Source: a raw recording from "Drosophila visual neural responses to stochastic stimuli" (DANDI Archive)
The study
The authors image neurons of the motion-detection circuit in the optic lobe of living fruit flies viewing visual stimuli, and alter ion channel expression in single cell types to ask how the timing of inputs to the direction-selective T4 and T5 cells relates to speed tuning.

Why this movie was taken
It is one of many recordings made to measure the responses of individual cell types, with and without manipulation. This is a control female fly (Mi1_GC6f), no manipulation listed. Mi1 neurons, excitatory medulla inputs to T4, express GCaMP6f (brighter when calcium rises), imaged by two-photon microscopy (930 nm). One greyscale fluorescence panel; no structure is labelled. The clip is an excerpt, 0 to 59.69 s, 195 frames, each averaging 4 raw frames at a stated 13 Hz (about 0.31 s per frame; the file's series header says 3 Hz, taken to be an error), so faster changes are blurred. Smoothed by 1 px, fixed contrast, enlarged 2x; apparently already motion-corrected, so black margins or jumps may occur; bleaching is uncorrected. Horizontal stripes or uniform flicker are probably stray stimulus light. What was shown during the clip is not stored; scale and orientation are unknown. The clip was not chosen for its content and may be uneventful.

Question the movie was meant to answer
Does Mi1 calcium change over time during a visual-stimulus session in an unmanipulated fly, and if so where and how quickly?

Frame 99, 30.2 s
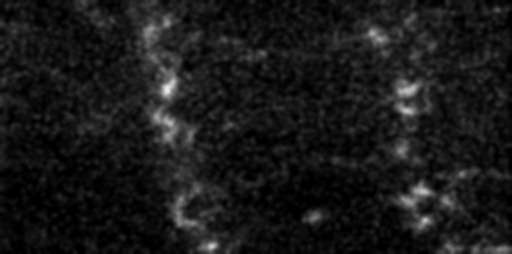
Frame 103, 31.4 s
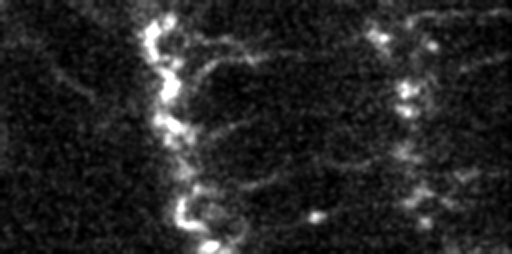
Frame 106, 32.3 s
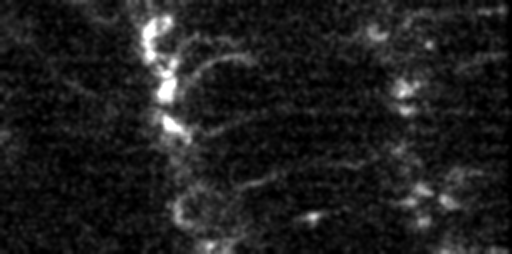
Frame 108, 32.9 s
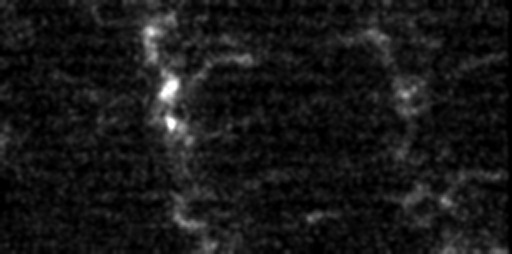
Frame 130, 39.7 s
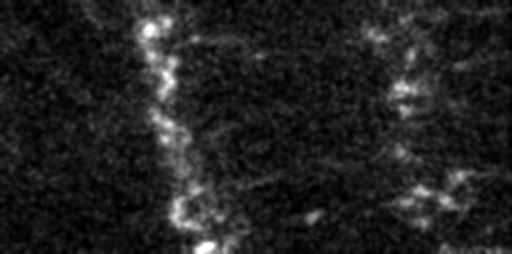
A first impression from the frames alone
One or two Mi1 columns hold high calcium for about 5 s while their neighbours fade within 1-2 s. Seen in the frames: these arbors brightened locally at 30.2 s, led the broad rise at 31.1 s, saturated, and stayed bright to about 36 s while both ends of the strand dimmed by 32.3-32.9 s. The curved neurite faded closely with them. From established knowledge: GCaMP6f usually decays in under a second, so indicator kinetics alone do not explain this. Inference: one or two cells had sustained input, lost inhibition for longer, or fired a plateau-like response. The duration roughly matches the stripe bout at 32.9-35.7 s, so these columns may have followed a local bright patch for a whole stimulus. This matters because Mi1 is treated as a fast input to T4.

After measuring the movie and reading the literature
One fly visual column stays active unusually long
In one recording of a normal fly, one small unit of Mi1 visual neuron branches, probably a single cell, became far brighter than its neighbours, stayed bright for about 3 to 5 seconds, and remained more active than before for about 28 seconds; the cause is untested.

What cannot be tested comes first: stimulus content, receptive fields and a calcium-insensitive channel are all missing. The event is seen; its cause is not.

Mi1 neurons carry fast light-increment signals to T4. In one of three control movies, one unit, two bright patches and the curved neurite beside them, departs from the rest: 4 of 26 measured sites, all on that unit. The patches peak at 6.7 and 9.6 times baseline, neighbours at 2-5. Clipping inflated the first duration estimate of nearly 5 s; in never-clipped pixels the unit stays above half-peak for 3.4 s and keeps half its peak late in the bout, while neighbours keep at most a fifth. Its decay constant is about 2.2 s against 0.5-1.0 s in neighbours. Against this, the distal neurite fades at 0.7 s.

The two patches are probably one cell. Their private fluctuations correlate at 0.92 after 37 s, above all 55 other site pairs (maximum 0.72), though at 0.74 in never-clipped pixels, and a faint fibre pointing at them brightens where 15 control lines do not. Before 29 s they were nearly silent and correlated only at 0.42.

The first reader suggested a response held for one stimulus. The evidence is mixed. The unit rises at 29.8 s, more than six times its largest earlier excursion and before the stripes that start at 31.4 s. But right-hand sites also rise at those frames, and broad transients precede the stripes of the next bout, so stripes are a poor marker of stimulus onset and a spontaneous start is not shown. What a single held response does not explain is the aftermath: excess in 83-93% of frames from 37 to 58 s, through gaps and two bouts, then baseline. The distal neurite shows it in only 17%.

The best explanation, at about 45%, is a temporary high-activity state in one Mi1 shaped by the bout. A local bright stimulus (30%) and photostress (15%) remain. Drift and focus are not supported. Averaging four raw frames blurs timing, clipping flattens peaks, and the one-minute excerpt hides whether the unit did this earlier or later in the session; none of these would make one unit differ from its neighbours within the same frames.

The nearest paper opened, PMC13211874, already reports a Mi1 plateau to light, and larger, slowly declining responses when C2 is silenced. What remains new is the lone unit and its aftermath. Neither other control movie shows it; smaller local events occur in the manipulated flies, one with drift. The source paper is unread. This is one event in one fly.

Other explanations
1. A local bright patch or column-specific stimulus, riding on the published Mi1 transient-plus-plateau response (about 30%). For: steep rise with the broad onset at 31.1 s; plateau mostly within one bout; possible quick fall at its end; right-hand rise at 29.8-30.2 s. Against: raised activity for 22 s after the bout, across gaps and two more bouts. Cannot be excluded without the stimulus.
2. Damage, photostress or an overloaded cell (about 15%). For: one unit, long excess. Against: full return to baseline; it still follows its neighbours afterwards (r 0.70 A, 0.54 B). No dose test possible.
3. Reduced feedback inhibition, for example from C2: a possible mechanism for the best explanation, not tested. For: C2 silencing enlarges Mi1 ON peaks and slows their decline. Against: no measurement of inhibition here.
4. Depth change (about 4%). Against: a check, and the fast return and follow-on transients. No red reference.
5. Another cell type or off-target label (about 4%). Not testable beyond shape.
6. Display, averaging, splice or stray light (about 2%). Clipping and 4-frame averaging distort height and timing but cannot make one unit differ from its neighbours in the same frames.

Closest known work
PMC13211874 (opened): the nearest. Mi1 GCaMP6f responds to full-field light with a transient, then a sustained plateau, and returns to baseline at light offset; C2 silencing raises the peak, which then declines slowly. Same: cell, indicator, plateau in a stimulus. What is left as new: one unit alone among its neighbours, and raised activity for 22 s after the bout.
PMC10882054 (opened): Tm9 cells vary in receptive-field size and temporal response, and in wiring. Same: column-to-column differences. Differs: other cell type, no sudden switch.
PMC6079023 (opened): optogenetic L1 activation for 1-8 s lowers Mi1 calcium. Same: seconds-long drive of Mi1. Differs: decrease, ex vivo.
PMC8891015 (opened): Mi1 receptive fields in voltage; no such event in the passages read.
PMC8371135, PMC7485980 (opened): neuromodulation in visual neurons; no match in the passages read.
PMC2324058 (not opened; abstract): femtosecond irradiation triggers calcium oscillations in cultured cells; a lead for photostress only.

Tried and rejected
Drift and focus: not supported as causes. Clipping as the cause: rejected for the plateau's existence, but it lengthened the first duration estimate (4.6-4.9 s to 3.4 s) and raised the fraction kept. A and B as independent cells: less likely (0.92 against a 55-pair maximum of 0.72), not excluded (0.74 in never-clipped pixels). A fibre signal by chance: rejected with 15 parallel lines. A purely spontaneous start: weakened by right-strand rises at the same frames and by broad transients before the stripes of bout 5. A matching right-strand plateau: none (z -4.2 to 4.1, ring 64.5). First event detector missed long events because its noise estimate included them; replaced. First fibre trace had a poor background; replaced. PMC5606228 and PMC4243710 could not be opened.

